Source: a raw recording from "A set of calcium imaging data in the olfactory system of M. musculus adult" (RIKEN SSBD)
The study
In vivo two-photon GCaMP imaging of the adult mouse olfactory system, from sensory neurons to mitral/tufted (M/T) cells, comparing activity during nasal airflow (natural breathing, artificial sniffing or continuous flow) and during odors at several dilutions.

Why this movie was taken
It is one trial of a series pairing benzaldehyde or valeraldehyde with periodic or continuous airflow. Here: valeraldehyde 1:100, continuous airflow (both inferred from file labels; the odor itself may be pulsed). The signal is from M/T cells in the olfactory bulb, probably dendrites in glomeruli (inferred); GCaMP variant not recorded. Both panels show the same 509 x 24 µm strip, 0.66 µm per pixel after 3x enlargement. Top: gray fluorescence, fixed contrast, lightly smoothed. Bottom: dF/F against the 47-52 s mean, 4 µm blur: black no change, red +30%, yellow +80%, white +150% or more, blue -25%, cyan -50%. 207 frames, 0.106 s apart, each the mean of 3 scans, from 47.0 to 68.8 s of a 76 s recording. Stimulus times are not recorded; onset near 54 s (about 7 s into the movie) is inferred from sampled trials of the series. No motion or bleaching correction; detector offset not subtracted. The recording was not chosen for its content and may be uneventful.

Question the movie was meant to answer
Does fluorescence along the strip change around the inferred odor time under continuous airflow, and if so where, in which direction and with what time course?

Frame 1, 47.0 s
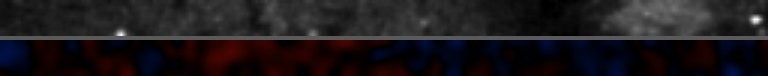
The strip crosses the surface of a mouse olfactory bulb, where mitral and tufted (M/T) cells probably spread their apical dendritic tufts inside glomeruli. Each glomerulus collects axons from sensory neurons sharing one odorant receptor; their glutamate depolarizes the tufts, calcium enters, and GCaMP brightens. Periglomerular and short-axon cells can hold M/T cells back, so an odor may excite some glomeruli and suppress others. Sensory neurons also respond to airflow itself, and sniffing normally delivers odor in pulses. Continuous flow should remove much of that rhythm, so the trial asks what valeraldehyde evokes when the nose is ventilated steadily.

About seven seconds before the inferred odor, the M/T cells appear to be at rest. One rounded patch near one end stands out from a darker gap beside it and is probably a glomerulus, its brightness reflecting dense GCaMP-filled dendrites or higher resting calcium; the rest is dim, diffuse neuropil. The few compact bright points could be cell bodies, dendrites cut across or autofluorescent deposits. Departures from baseline are weak and patchy in both directions, and the brighter patch shows no coherent rise. A faintly positive stretch in the dimmer neuropil could be slight spontaneous activity, but noise over a low baseline explains it equally well.

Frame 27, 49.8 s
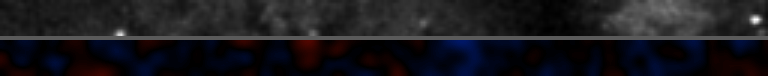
The M/T cells stay at rest, with no sustained or coherent calcium change in the nearly three seconds since the last note. The probable glomerulus keeps its brightness and outline, so its dendrites are probably holding a stable calcium level. In the dim neuropil, weak departures from baseline change sign and place within about half a second and do not follow the glomerulus's borders. A tuft driven by its sensory axons would be expected to brighten as a unit and then fade with GCaMP's slower decay, so photon noise over a low baseline is the likelier source. The faintly positive stretch noted at the start was already gone within half a second, which weakens the idea of spontaneous activity there.

If the airflow is already running, it is not driving a visible change in these cells. Steady tonic input cannot be excluded, because the 47-52 s reference would absorb it.

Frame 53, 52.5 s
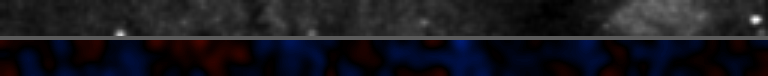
A stretch of dim neuropil at the end farthest from the probable glomerulus probably underwent a brief, weak calcium rise. A first increase of about 4% at 51.6 s was gone by 51.9 s; a second reached about 8% at 52.1-52.2 s, locally 12%, and ended by 52.5 s. Both are small, but the second is about five times the usual fluctuation of this stretch and lasted about 0.3-0.4 s. It was strongest over the outer 90 µm and weaker in the adjoining stretch, fading out near a darker gap in the neuropil, so one glomerulus or two neighbors could have been excited.

The timing, about two seconds before the inferred odor, favors spontaneous activity or a stray airflow input, though onset is uncertain. Slight tissue movement in depth remains possible, although the compact bright points and the probable glomerulus kept their positions and brightness. The glomerulus did not join in, so any activation was local. No sustained response has begun.

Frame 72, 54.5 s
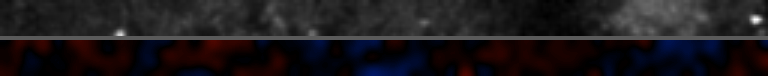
The M/T cells show no clear odor response yet, even though this interval passes the inferred onset near 54 s. The true onset is unknown, and odor travel, sensory transduction and GCaMP's rise could all add delay.

The neuropil farthest from the probable glomerulus brightened weakly again, near its outer end at 52.8-53.1 s and then up to the darker gap at 53.9 s, but was mixed by 54.2 s. Tufts in that territory may be receiving intermittent input, from spontaneous firing or residual airflow drive. However, each rise stays below about 30%, shifts in extent and vanishes within a few tenths of a second, so noise or slight tissue movement remains possible. The recurrence also weakens any link between the earlier rise and the odor.

The middle neuropil dips weakly but flips sign at 53.6 s, which argues against sustained inhibition. The glomerulus is faintly below baseline in parts from 53.9 s, too slight and patchy to call suppression.

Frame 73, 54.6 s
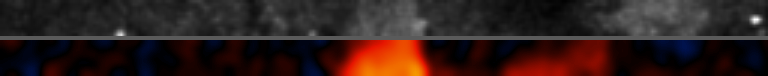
Two groups of M/T dendrites have just been excited, probably by valeraldehyde reaching sensory neurons whose axons end here. The middle neuropil brightened as a unit over about 55 µm, a plausible width for one glomerulus, to about 40% above baseline on average and 60% at most, with fairly sharp sides. A second stretch, in the dark gap beside the bright probable glomerulus, rose more weakly, by about 10-20%. Both switched on within one 0.1 s frame, as expected if synchronous glutamate release depolarized the tufts and let calcium in.

The bright glomerulus and the neuropil at the far end have not joined in, so the drive is either selective for some receptors or reaches some glomeruli sooner than others. Tissue movement is unlikely, because the glomerulus kept its outline. The timing fits the inferred onset plus a delay, but a strong airflow-driven burst is not yet excluded. The dark gap evidently holds responsive dendrites, so resting brightness was a poor guide to where glomeruli lie.

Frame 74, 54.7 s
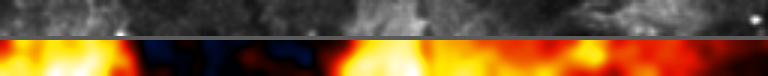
The M/T cells are now in a broad, strong excitation, about 0.1 s after the first dendrites responded. The far-end territory jumped from baseline to roughly 90% across about 90 µm, the middle unit climbed to about 115%, and the neuropil just beyond it, the dark gap and the bright glomerulus rose by about 70%, 60% and 35%.

Staggered onsets are probably set by how quickly each receptor's sensory neurons reach threshold; at 1:100, many receptors could be engaged, with local excitatory circuits adding drive. In other work, glomeruli activated by one odorant also differ in the onset of their glutamate input (PMC8059884). A strong airflow burst still cannot be excluded.

About 125 µm between the far-end and middle territories stays near baseline, with sharp edges, so tissue movement is an unlikely cause. Its tufts may lack a matching receptor or be held back by inhibition, though no clear dip shows. The far-end response stops well short of the darker gap near which the earlier weak rises faded. That gap therefore lies inside the silent stretch and may divide it into two territories.

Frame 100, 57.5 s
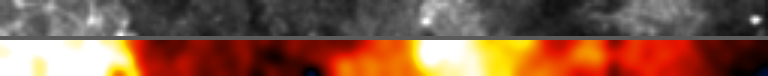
The M/T cells are driven in a regular rhythm: five bursts peak near 54.9, 55.5, 56.1, 56.7 and 57.3 s, one every 0.6 s. The middle unit swings between about 100-120% and, after the second burst, 25-35% above baseline, and the bright glomerulus between about 60-70% and 10%. The far-end tufts exceed 150% at each peak and never fall below about 100%, their branches standing out around dark, unlabelled spaces. The middle unit leads each burst by slightly less than 0.1 s over the far end and the 40 µm of neuropil beyond the middle unit, so this neighbor is probably a separate glomerulus with its own timing.

One shared clock must drive them all. No such rhythm was detectable before the response, and 0.6 s is the artificial-sniff interval of this series, so odor arriving in machine-timed pulses is likelier than residual breathing. GCaMP decay between pulses explains the dips without inhibition.

The poorly responsive stretch behaves as two halves. The half beside the far end rises slowly to about 15-20%, whereas the half beside the middle unit peaks near 20% in the troughs, about 0.4 s after the middle unit. Late input, or inhibition during each burst, could cause this; noise would not repeat so regularly.

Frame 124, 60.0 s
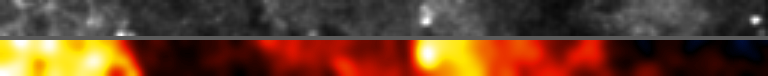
The M/T cells keep following the 0.6 s rhythm, with four more bursts peaking near 57.9, 58.5, 59.1 and 59.7 s and troughs near 57.6, 58.2, 58.9, 59.4 and 60.0 s. In each cycle the bright glomerulus swings between about 60% and 5% and the middle unit between about 100% and 20-30%, whereas the far-end tufts fall only to about 95-100% and the 40 µm unit to 65-70%. Input there is probably stronger or longer, leaving less time for calcium to clear. Peaks barely decline over these cycles, so the odor drive is adapting little.

The poorly responsive half beside the middle unit still runs opposite to it, about 6% above baseline at the middle unit's peaks or just after them and 20% in the troughs. Repetition in every cycle points to late input or burst-locked inhibition. Breathing-related movement fits less well, because the compact bright points shift by less than about 0.5 µm.

A compact body about 8 by 12 µm, at the border of the middle and 40 µm units, now stays bright through the troughs at roughly 100% or more. Its size suits a soma or thick dendrite that accumulates calcium from burst to burst.

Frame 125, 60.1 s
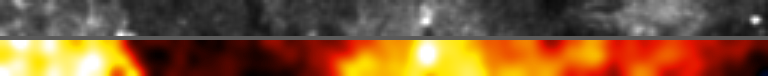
The M/T cells have just entered the next burst of the 0.6 s series, with most territories climbing out of the 60.0 s trough together within one 0.1 s frame. The middle unit rises from about 18% to 65%, the dark gap from 23% to 50%, and the bright glomerulus from near baseline to about 35%. The far-end tufts strengthen only from about 95% to 110% and the 40 µm unit from about 70% to 80%, because these two reach each peak slightly less than 0.1 s after the middle unit. Such synchrony, on a fixed clock, suggests a renewed odor pulse reaching many receptor types at once.

The poorly responsive half beside the middle unit falls from about 19% to 14% as the others rise, as it has in earlier cycles. A fall locked to each burst is hard to explain by noise; fading of a late input, or inhibition evoked by its neighbors' burst, fits better. Structures inside the glomerulus brighten in place, so movement adds little to the rise.

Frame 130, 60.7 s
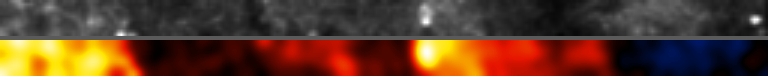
The M/T cells complete one burst, the tenth of the series, and drop toward another trough in about half a second. Most territories peak at 60.2-60.4 s, the middle unit first and the far-end tufts and 40 µm unit, at or near 150% or more, about 0.1 s later.

Calcium then falls unevenly. The middle unit drops from about 100% to 10% by 60.7 s, while the 40 µm unit keeps about 55% and the far end about 80%, consistent with stronger or longer input there.

The bright glomerulus drops from about 57% to about 4% below its pre-odor level, and nearby dim neuropil dips equally. In earlier cycles these stayed at or above baseline in the trough. GCaMP decay alone should not undershoot, so some tonic activity has probably been lost, through inhibition or because sensory drive has paused. The poorly responsive half beside the middle unit again rises as the burst fades, from about 5% to 16%, as in the earlier cycles.

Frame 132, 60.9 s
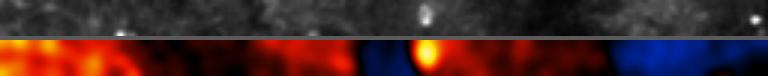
The M/T cells sink deeper into the trough and the burst due at about 60.8-60.9 s does not come, so the rhythmic odor drive has probably stopped. Two territories now sit below their pre-odor calcium level. The middle unit, still 10% above baseline at 60.7 s, is about 5% below by 60.9 s, and the bright glomerulus deepens to about 12% below. The deficit respects these borders, so it is a property of these tufts rather than a shared tissue shift. GABA from periglomerular and short-axon cells could contribute, as could loss of tonic glutamate input; in other work, calcium suppression in M/T cells was nearly always matched by reduced glutamate drive (PMC8059884). The poorly responsive half beside the middle unit holds near 18% above.

Elsewhere excitation is fading: the far-end tufts drop to about 40% and the dark gap to 5-10%. In the 40 µm unit the neuropil falls to about 20%, but the compact body at its edge remains near 100%. This could be a soma or thick dendrite clearing calcium slowly.

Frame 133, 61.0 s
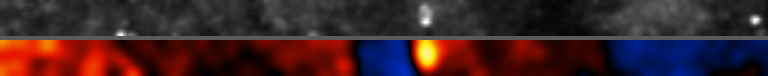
The middle unit sinks further below its pre-odor calcium level, from about 5% to 12% below, deepest beside the compact body. Simply clearing odor-evoked calcium should end at baseline, so its M/T tufts have probably lost some tonic activity, either through GABA from periglomerular and short-axon cells or because sensory or airflow drive has lapsed.

The bright glomerulus does not deepen, holding about 10% below, and the compact body beside the middle unit holds near 100% without shifting. The poorly responsive half eases from about 18% to 12% near the middle unit. These unequal changes do not fit a simple tissue shift.

The far-end tufts fade from about 37% to 26% but stay well above baseline, and no territory starts the burst that the 0.6 s rhythm would have produced.

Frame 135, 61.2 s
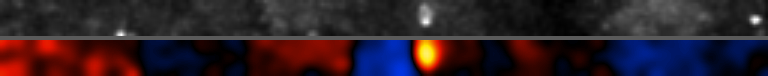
The M/T cells keep losing the odor-evoked calcium of the last burst, and the 0.6 s rhythm does not resume. The far-end tufts fade from about 26% to 15% above baseline, and the 40 µm unit's neuropil from about 13% to 2%. Their smooth decline, with a time constant near 0.3 s, fits GCaMP decay after input ends. The middle unit deepens to about 15% below its pre-odor level and the bright glomerulus stays about 10% below rather than recovering, so reduced tonic drive or lingering GABAergic inhibition remains plausible.

The poorly responsive stretch now splits: its half beside the far-end tufts slips from about 7% above to slightly below baseline, while the half beside the middle unit holds near 11%. The border coincides with the darker gap in the neuropil, so these are probably separate territories.

The compact body stays near 100% as its surroundings fade, the behavior of a soma or thick dendrite that clears calcium slowly.

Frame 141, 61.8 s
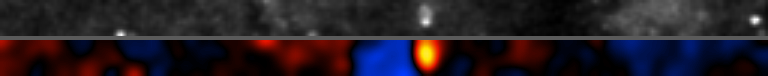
The M/T cells have stopped following the odor rhythm. Bursts had come every 0.6 s, yet about 1.5 s has now passed since the last without another, so the drive has ended. The far-end tufts, the most strongly excited territory, fade smoothly from about 15% to 5% above baseline without a rebound, as expected when GCaMP unbinds calcium and glutamate input has lapsed.

The bright glomerulus recovers slightly, from about 10% to 6% below baseline, whereas the middle unit stays about 15-20% below with unchanged borders. Prolonged GABAergic inhibition or lost tonic drive could sustain this local deficit. In a companion trial with periodic airflow, both territories follow each airflow pulse before any odor, so part of their resting calcium here may depend on airflow.

The adjacent compact body loses only a little of its excess, to about 80-90%, and the neighboring poorly responsive half stays about 5-10% above. Such differences between neighbors argue against movement as the cause.

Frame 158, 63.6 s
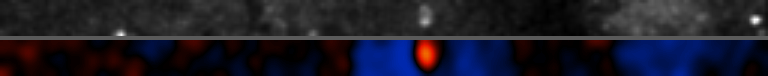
The M/T cells have settled into a quiet, partly depressed state after the odor response: no new burst appears, now about 3.3 s after the last peak. The far-end tufts hover within about 5% of baseline.

The compact body beside the middle unit fades steadily, from about 80-90% to 40-50% above baseline, without moving. This fits slow calcium clearance from a soma or thick dendrite, with a time constant near 3 s, about ten times slower than the neuropil around it; prolonged firing of that cell would look the same. The adjacent poorly responsive half also loses its small excess by about 63.0 s.

The middle unit stays about 15% below baseline, easing only slightly, and the bright glomerulus remains about 6-8% below. Because these deficits outlast the neighboring excess, one shared depth shift explains them less well; lost tonic drive or prolonged GABAergic inhibition fits better. The 40 µm unit slides to about 5% below from 62.5 s, so its tufts may also lose some tonic activity, although uncorrected bleaching could contribute.

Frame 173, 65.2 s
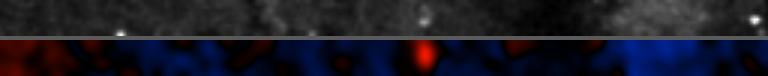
The middle unit's M/T tufts are slowly regaining their pre-odor calcium level. Their deficit eases unevenly from about 14% to roughly 5-7% below baseline by 65.2 s. Bleaching would only accumulate, so this recovery rules it out as the main cause there. Fading GABAergic inhibition or returning tonic drive fits better.

The bright glomerulus does not follow: it fluctuates around 7-8% below baseline, and the 40 µm unit stays about 4-5% below. Each may recover on its own schedule, though bleaching could contribute to these flat deficits.

The compact body continues its slow decline, from about 40-50% to 25-30% above baseline, without moving, supporting slow calcium clearance.

The outermost 45 µm or so of the far-end territory rises briefly by about 6-7% at 64.5 s and turns positive again at 65.2 s. These resemble the weak pre-odor rises and may be spontaneous activity, though they are close to noise. No new odor burst appears.

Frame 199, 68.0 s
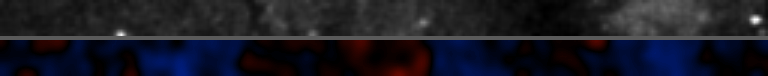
The M/T cells stay near rest, with no new odor-like burst about 7.7 s after the last peak. The middle unit completes its recovery: its deficit of about 5% is gone by about 66.5 s, and it then sits level with or a few percent above its pre-odor calcium, in patches. Returning tonic drive or fading inhibition could restore it.

The 40 µm unit on the other side of the compact body stays about 3-5% below baseline, and the bright glomerulus recovers only slightly, from about 8% to 5-6% below. Lingering inhibition, reduced tonic drive or bleaching could hold these down. The same pattern, with the middle unit recovering and the other two staying low, appears in a repeat trial, so chance drift is an unlikely explanation.

The compact body nearly finishes its slow decline, from about 30% to 10% above baseline by 67.0 s, and stays visible in place. This fits a soma or thick dendrite finally clearing its calcium. The far-end rise reached about 8% at 65.3 s and had vanished by 65.6 s, so it was not sustained activation.

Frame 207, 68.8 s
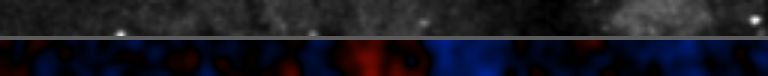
The M/T cells stay near rest through the end of the clip, about 8.5 s after the last burst, with no new odor-like response. The far-end tufts only flicker within about 3% of baseline, as noise over a low baseline would, and the poorly responsive half beside them turns about 5% positive at 68.2 s and loses it within a few tenths of a second.

The 40 µm unit is the steadiest exception, about 5-9% below its pre-odor level, and the bright glomerulus stays about 5-6% below. Such persistence for seconds after the odor drive ended suggests reduced tonic input or lingering GABAergic inhibition, although slow depth drift and bleaching remain possible for deficits this small.

The middle unit flickers between about 3% below and 7% above baseline, with one patch near 10% at 68.8 s. That instability favors noise or weak spontaneous input over sustained excitation, and it shows that the earlier deficit here is over. The compact body holds its place within about 5% of baseline, so its calcium has probably cleared.

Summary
In the olfactory bulb, sensory axons excite mitral/tufted (M/T) tufts within glomeruli, and GCaMP reports the resulting calcium. The tufts were quiet from 47.0 s except for brief far-end rises below about 10%. At 54.6 s the middle unit and, more weakly, the dark gap switched on; at 54.7 s the far end, the 40 µm unit and the bright glomerulus followed. Excitation then came as ten regular bursts, one every 0.6 s, peaking from about 54.9 to 60.3 s. The far end and 40 µm unit exceeded 150% at the peaks, the middle unit reached about 100-120% and the bright glomerulus about 60-70%. The expected eleventh burst did not come, and neuropil calcium decayed with a time constant near 0.3 s. The middle unit and bright glomerulus fell below their pre-odor level, while a compact body between the middle and 40 µm units cleared over several seconds.

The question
Yes: fluorescence clearly changed near the inferred odor time. It rose abruptly at 54.6 s, spread to most territories within about 0.1 s, and lasted about six seconds in 0.6 s bursts. The far end, 40 µm unit and middle unit responded most, the bright glomerulus less. The stretch between the far-end and middle territories rose by at most about 20%: its half beside the far end slowly, its half beside the middle unit mainly in the troughs between bursts. Decreases followed the last burst: the middle unit reached about 15-20% below baseline near 62 s and recovered by about 66.5 s, whereas the bright glomerulus stayed about 5-10% below and the 40 µm unit settled about 4-9% below until the end. A repeat trial reproduced the order, rhythm and deficits. Valeraldehyde is the probable cause, but without recorded odor and airflow timing, or an odor-free trial, neither that cause nor the effect of continuous flow can be established.

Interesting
First, the response was strictly rhythmic at 0.6 s despite the continuous-airflow label, whereas no such rhythm was detectable before or after it. Under periodic airflow, a companion trial shows a 0.6 s rhythm before the odor too. Pulsed odor in a steady airstream is therefore the likeliest drive, and residual breathing unlikely. I am confident of the rhythm and fairly confident of this reading; recording odor concentration and respiration would settle it.

Second, the poorly responsive half beside the middle unit peaked about 0.4 s after it in nearly every cycle. Late sensory input or inhibition during each burst could set this phase. I am confident of the timing, not the mechanism; imaging sensory axons or glutamate release in the same glomeruli would separate them.

Third, the two territories that first fell below baseline, the middle unit and bright glomerulus, are among those most strongly driven by airflow alone in the periodic trial. Reduced tonic airflow-driven input could explain their deficit, as could GABAergic inhibition; a further airflow-following territory dipped only about 4%, so the link is incomplete. Confidence is moderate that the deficit is real and low for its cause; local GABA-receptor block would test it.

Fourth, the compact body still held about 80-90% at 61.8 s and cleared with a time constant near 3 s, about ten times slower than neuropil. It may be a soma or thick dendrite with slow calcium clearance or prolonged firing. I am fairly confident of the slow decay; volume imaging with targeted electrical recording would identify it.

